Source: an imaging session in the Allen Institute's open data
# In a resting mouse, gratings make the inhibitory cells of visual cortex beat four times a second

This mouse ran for much of the first 23 minutes of its session and then mostly sat still. It saw the same kinds of drifting stripes in both states, and the inhibitory cells of its visual cortex treated them very differently. During running they rose or fell smoothly. At rest, a grating often sent them into a train of shared pulses, about four per second, and the pulses came faster as contrast increased. Rest in front of a blank screen hardly ever did this.

Beneath the rhythm lay a second surprise. Three quarters of these inhibitory cells became less active as the stimulus grew stronger, most steeply during running, and a fifth stayed switched on through six minutes with nothing to see.

## The cells and the experiment

Cortical inhibition comes from several families of interneurons. Parvalbumin cells inhibit the cell bodies of excitatory neurons, and somatostatin cells inhibit their dendrites. VIP cells mainly inhibit other interneurons. Neurogliaform cells, common near the surface, spread a slow and diffuse inhibition. In this adult male mouse, the calcium indicator jGCaMP8s was targeted to all inhibitory cells. Their families were not identified, so any family name given to a group below is a guess.

The recording covers 551 cell bodies in primary visual cortex, in eight planes from 20 to 286 µm deep, spanning layer 1 and layer 2/3. Cells that appeared in two planes count once. Activity is given as fluorescence above each cell's own low baseline, and a constant offset in the signal makes these percentages underestimates. The mesh of fibres between the cell bodies, called neuropil, here shows inhibitory axons and dendrites and gives a pooled measure of the local inhibitory network. Each plane was imaged about 11 times a second. Because the planes were visited in turn as four pairs, the pooled signal has about 43 samples a second, enough to show individual pulses.

The mouse watched passively for an hour on a running disc, starting with 20 seconds of grey screen. Gratings drifted in one of eight directions for two seconds, with one second of grey between them. One block varied contrast from 5% to 80% at a drift rate of 1 Hz. The next held contrast at 80% and varied drift from 1 to 15 Hz. Six minutes of grey screen followed, and then both blocks ran again. Occasionally a grating was left out. The logged stimulus times ran 20 seconds early and are shifted here. The contrast, drift rate and direction of each trial are inferred from its condition number and agree with the cells' responses, though the absolute directions are unverified.

## A rhythm that needs both rest and a stimulus

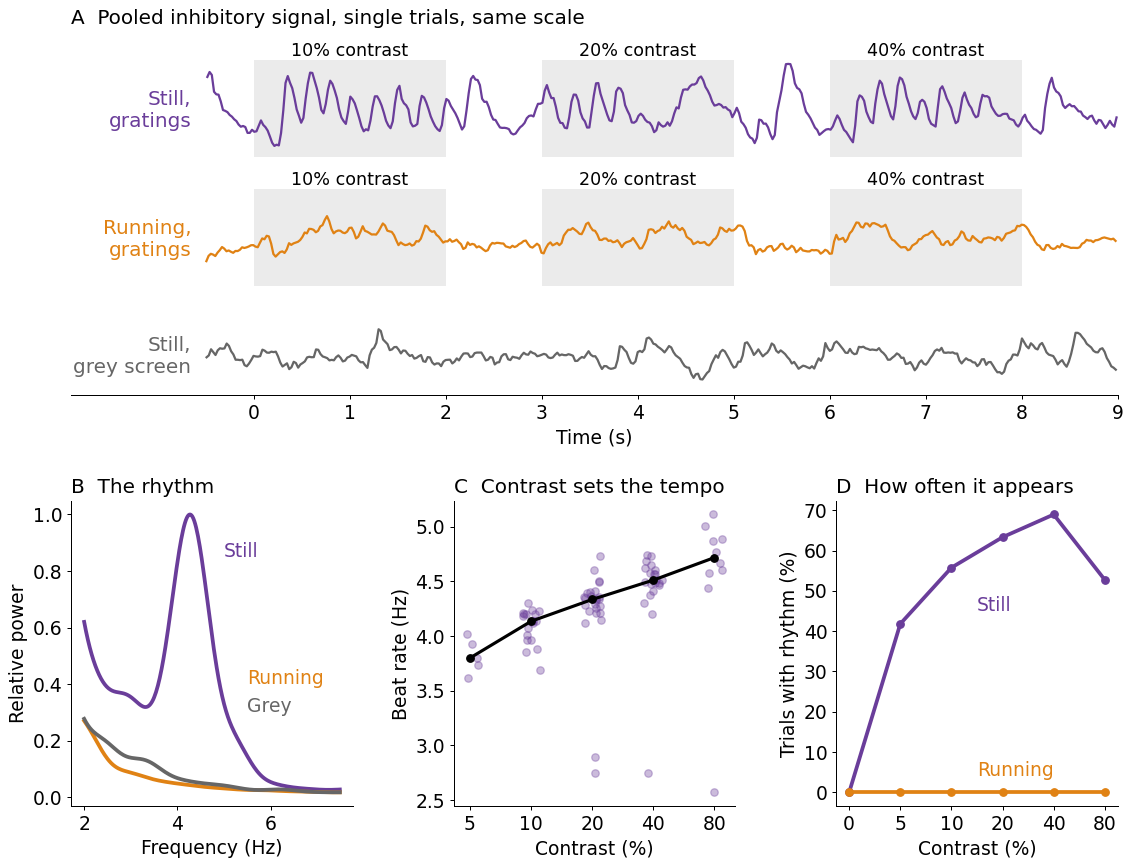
**The inhibitory network oscillates when a still mouse sees a grating.** The pooled signal first dipped, about a quarter of a second after the grating appeared. It then rebounded into pulses at about 4.3 Hz, plain to see in single trials (panels A and B). A trial counts as rhythmic here if its 3–6 Hz fluctuation was at least twice the grey-screen average. In the contrast blocks, 159 of 280 still trials (57%) were rhythmic, against none of 249 running trials (panel D).

Stillness alone was not enough. The network was rhythmic in only 2% of equally long stretches of grey screen, and in 3% of those that came more than ten seconds after the last movement. It was rhythmic in none of the 16 still trials in which the grating was left out. Even small movements interfered. In the second contrast block, the rhythm appeared on 5 of 40 trials in which the mouse shifted during the grating, and on 139 of 208 in which it had been motionless since at least three seconds before.

The mouse ran early and rested late, so elapsed time is a rival explanation. The high-contrast blocks, where running and rest alternated, argue against it. There, slowly drifting gratings produced the rhythm on 46 of 142 still trials and on none of 53 running trials. Not all rest was alike, however. The same 80%, 1 Hz gratings evoked it on about 60% of still trials in the middle two blocks and on 26% in the last.

Other work has described visually evoked 3–5 Hz swings of membrane potential in mouse visual cortex (Einstein and colleagues, 2017) and has tied such rhythms to the visual thalamus (Nestvogel and McCormick, 2022). This may be the same rhythm, seen through the interneurons, although Einstein and colleagues found theirs about equally often at high and low arousal. One possible mechanism is that rest leaves the loop between thalamus and cortex prone to alternating silence and rebound, and a grating supplies the push. The thalamus was not recorded here, and the rhythm's origin under passive viewing is debated.

**Contrast sets the tempo.** The network beat at 3.8 Hz for 5% contrast, and at 4.1, 4.3, 4.5 and 4.7 Hz for 10%, 20%, 40% and 80% (panel C). Each doubling of contrast added a little over 0.2 Hz. The rank correlation between contrast and tempo was 0.74 across the 80 trials with the cleanest beats and 0.53 across all rhythmic trials, and the same progression appeared in both halves of the block. The cell bodies, with the surrounding neuropil removed, gave the same frequencies from 10% to 40% contrast, though only weak peaks at 5% and 80%.

All these gratings drifted at 1 Hz, so the network was not copying the stimulus or a fixed multiple of it. Nor would breathing or vibration be expected to follow contrast so closely. The circuit behaves like an oscillator whose silent phase ends sooner when it receives more input. The first dip also bottomed out sooner, at 0.19 seconds for 40% contrast against 0.28 for 5%, though stronger visual signals may simply arrive earlier.

More input did not always mean more rhythm. It appeared on 69% of still trials at 40% contrast and on 53% at 80%, a gap that could be chance, but at 80% it typically began only after about 0.9 seconds. Gratings drifting at 8 Hz produced it on none of 68 still trials, although 15 Hz gratings met the criterion on 19%, mostly with brief, irregular bursts. Orientation also mattered, for no obvious reason. The gratings taken to be oblique evoked the rhythm on 68% of still trials, against 45% for horizontal and vertical ones. The high-contrast blocks repeated the difference at 1–2 Hz drift, 45% against 21%, but not at faster rates.

## Most interneurons are turned down by contrast

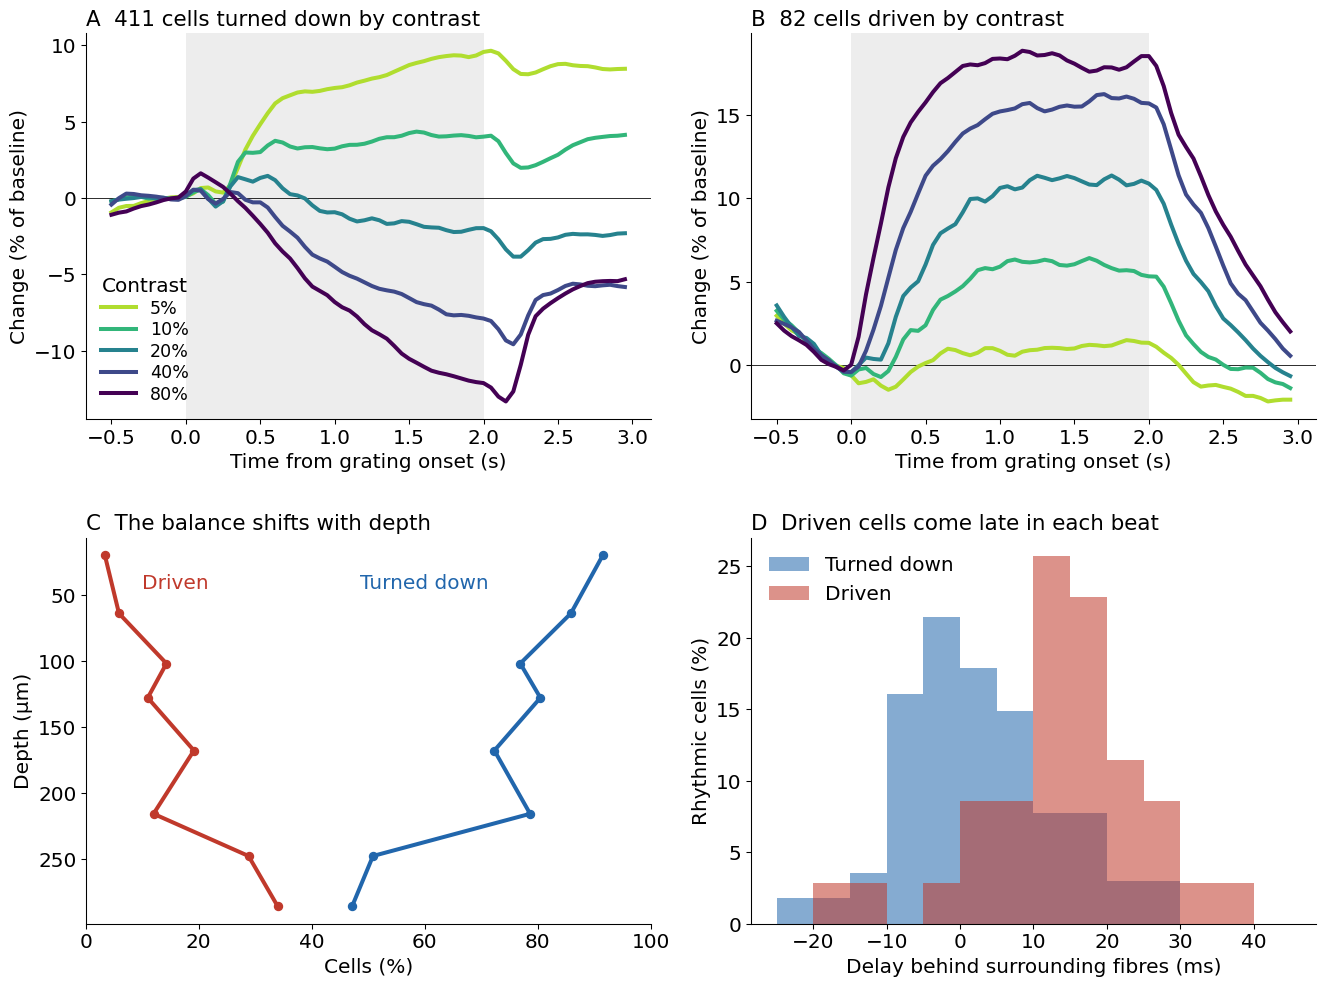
**Strong gratings quiet most of these cells and excite a deeper minority.** Activity fell as contrast rose in 411 cells (75%) and increased in 82 (15%). With contrast labels shuffled, no cell did either. The two groups are called turned-down and driven cells below (panels A and B). The decline was real suppression, since 377 cells were less active during an 80% grating than when the grating was left out. It was also present in raw fluorescence, before any neuropil was removed.

Cells largely kept their character between the running block and the resting block half an hour later, with their contrast dependence correlating at 0.77. The decline was nearly three times steeper in the running block, however, where it was reliable in 71% of cells, against 38% at rest.

The balance changed with depth (panel C). In the two shallowest planes, 88% of cells were turned down and 5% were driven. In the two deepest, the figures were 49% and 31%. Driven cells reached half their response to a strong grating in about 0.25 seconds. They preferred slow drift, and 85% distinguished between directions, against 45% of turned-down cells. Turned-down cells gave a small initial blip and then sank, reaching half their fall at 0.85 seconds, though the slow fading of calcium signals exaggerates that delay.

The rise of turned-down cells at 5% contrast is partly recovery from the previous grating. At rest, the group as a whole rose no more than when a grating was left out. During running it rose about twice as much, 14% against 7%, although only six omitted trials support that comparison.

VIP cells are known to favour faint gratings and to be suppressed by strong ones, with somatostatin cells doing the reverse, and the two families inhibit each other (Millman and colleagues, 2020). The simplest reading is that strong gratings recruit somatostatin and perhaps parvalbumin cells, which then silence the interneurons above them. Yet 75% is too large a share to be VIP cells alone. A survey of molecularly identified interneurons found most families mainly excited by gratings, with mixed responses in VIP cells and the neurogliaform family, and only the Sncg family uniformly suppressed (Bugeon and colleagues, 2022). Its gratings lasted half a second, which may explain part of the difference. In the first half second here, contrast turned down only 9% of cells.

**Driven cells come slightly late in each beat, and respond less when the network is beating.** The rhythm reached cell bodies at every depth. With the surrounding neuropil signal entirely subtracted, 227 cells (41%) pulsed in step with it and only six pulsed against it. The exact count depends on that subtraction, from 122 when it is deliberately excessive to 364 when it is the usual amount. The one-sidedness argues against brain motion, which should brighten some cells while dimming others.

Within a cycle of about 230 ms, the 35 rhythmic driven cells lagged the 168 rhythmic turned-down cells by about 13 ms (panel D), so the two groups pulsed almost together. The lag had the same sign in most planes and in separate halves of the trials. Its size is less certain, between 5 and 23 ms depending on how much neuropil is removed. Somatostatin cells are known to receive excitatory synapses that strengthen during a burst, which would recruit them late in each pulse. Slower calcium signals in these cells could produce the same lag.

On rhythmic trials, driven cells rose by 5% on average, against 11% on still trials without the rhythm. The gap remained when contrast and direction were matched. The population nevertheless kept most of its information. Its activity identified which of eight directions had been shown on 77% of held-out rhythmic trials, 86% of other still trials and 91% of running trials, where chance is 12.5%. The difference between the two kinds of still trial was only marginally significant. The silent phases may cut into the visual response, or a strong response may prevent the rhythm from starting. This recording cannot tell which.

## Two sets of cells trade places

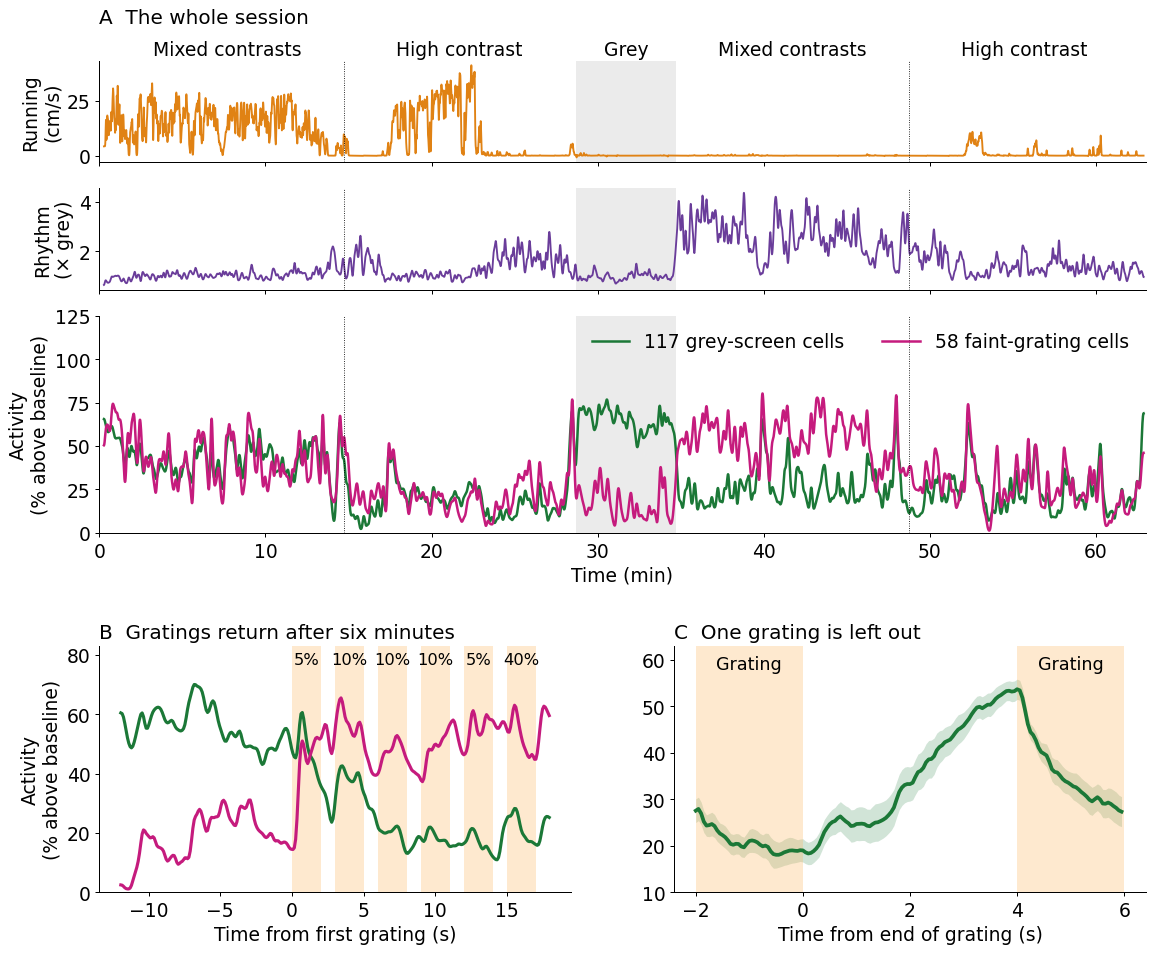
**At rest, even faint gratings change which interneurons are active.** Average inhibitory activity differed only modestly between motionless periods of grey screen and of the contrast block that followed, at 25% and 19% above baseline. That average hid a large exchange between cells at the two ends of a continuous range (panel A). Leaving the driven cells aside, 117 cells were more active on grey by at least a fifth of their baseline. These grey-screen cells averaged 65% above baseline during the six blank minutes and 26% afterwards. Another 58, the faint-grating cells, did the opposite, going from 16% to 54%. Nearly all of those (56) were turned down by contrast, so they favoured weak stimulation over both strong stimulation and the long grey screen.

The exchange took seconds (panel B). The first grating after the pause happened to have only 5% contrast, and the mouse had not moved for about half a minute. The rhythm began on that trial. Faint-grating cells jumped from 20% to 49% within two seconds, and grey-screen cells lost most of their extra activity within about six. Slow drift of the focus cannot explain so abrupt a change in opposite directions, and the neuropil around both groups changed little.

Grey-screen cells showed the same character on other occasions. When a grating was left out at rest, the group climbed on all 16 trials (panel C). After a small initial rebound it stalled near 25% until about 1.5 seconds after the previous grating, then rose to 54% by four seconds. When the gratings stopped at the end of the session, it went from 19% to 69%. These cells had barely faded after six minutes of grey, so they do not look like detectors of surprise. More probably they fire steadily by default, and each grating leaves a suppression that outlasts it. For them, the usual one-second gap between stimuli is far from a resting baseline.

Faint-grating cells lay near the surface, with 51 of the 58 in the upper four planes, and 74% of them pulsed with the rhythm. Some neurogliaform cells are known to be most active in synchronised resting states (Bugeon and colleagues, 2022), which makes them a candidate. A tempting guess is that the rhythm excites these cells and that their slow inhibition holds the grey-screen cells down.

Several observations limit that guess. Only about half of the 58 were reliably more active on trials with a stronger rhythm, and the group also responded to faint gratings during running, when there was no rhythm. Nor was it always quiet on grey. It matched the grey-screen cells, at about 60%, while the mouse ran before the opening blank screen, and it rose to about 50% when the session ended. Within each block the two groups tended to rise and fall together, even at rest, with correlations of 0.35 in the resting contrast block and 0.8 during running. The full exchange was seen only once.

## With nothing to see

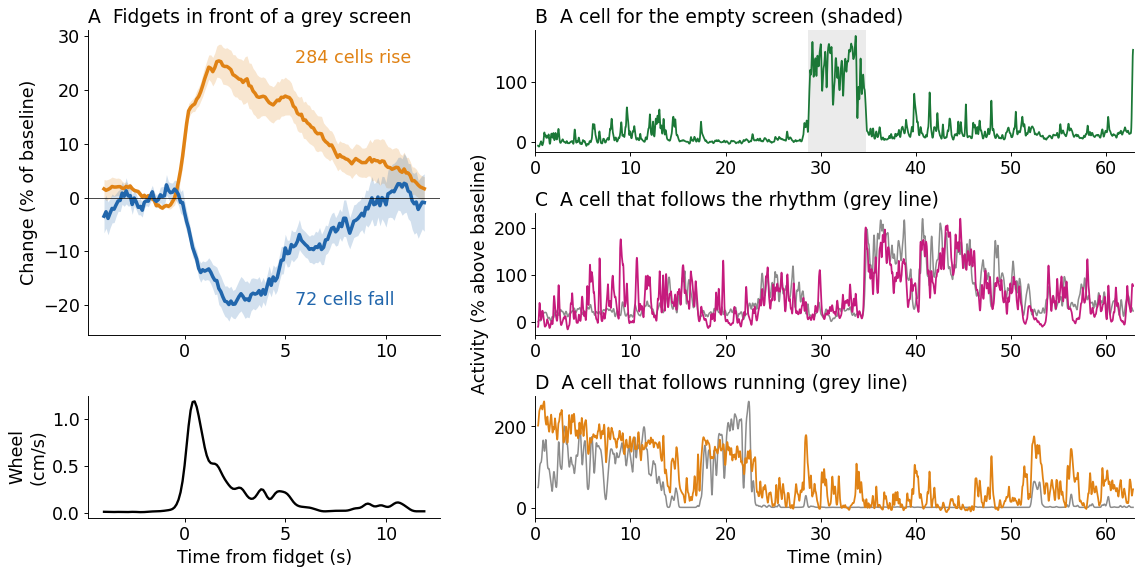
**A fidget reorganises inhibition for several seconds.** The mouse did not run during the six minutes of grey screen, but it made 12 isolated fidgets that typically moved the disc by about 2 cm. These raised activity in 284 cells and lowered it in 72, where chance would give about six each way (panel A). The rising cells peaked at 1.7 seconds and had fallen only halfway back by 6.5 seconds, well after most of the movement.

A cell's response to fidgets predicted its response to real running during gratings, with a rank correlation of 0.55. Running itself raised activity in 439 cells and lowered it in 41. Cells that fell with a fidget were more often members of the rhythm than cells that rose, 61% against 34%. Pairs of cells that fluctuated together on grey also tended to vary together from one grating to the next. That resemblance was stronger at rest (correlation 0.45) than during running (0.19).

Spontaneous and evoked activity therefore seem to share a common influence, probably arousal carried by acetylcholine or noradrenaline. It is an inference, because no pupil measurements were available.

**A few extreme cells lean heavily on one influence.** One cell at 102 µm sat 123% above baseline through the long grey screen, against 4% during the first high-contrast block (panel B). It returned to 129% when the gratings finally ended. Yet it stayed at baseline during the opening grey screen, when the mouse was running, so it may need rest as well as an empty screen.

Another cell at the same depth followed the strength of the rhythm across the hour with a correlation of 0.78, where the typical cell gave −0.28 (panel C). It also answered faint gratings during running, without any rhythm. A third, at 286 µm, averaged 135% during running and 36% at rest under the same gratings and was turned down by contrast, as an arousal-driven VIP cell might be (panel D). These cells were picked as extremes, and most others mixed the three influences more evenly. They suggest that neighbouring interneurons can weight visual suppression, rhythmic input and arousal very differently.

## What this session shows

In this one mouse, a stronger stimulus did not simply recruit more superficial inhibition. It changed which cells supplied it. At rest, one set was most active on an empty screen, a shallow set with faint gratings, and a deeper minority with strong ones. The cells responded smoothly during running and often in pulses at rest, and contrast set the pulse rate.

The cell families, the connections between the groups and the role of the thalamus remain guesses. So does the role of experience. Familiar stimuli are known to promote 5 Hz oscillations in visual cortex (Gao and colleagues, 2021), but this mouse's earlier exposure to gratings is unknown. Its rhythm was already present during a pause in running about 15 minutes into the session.

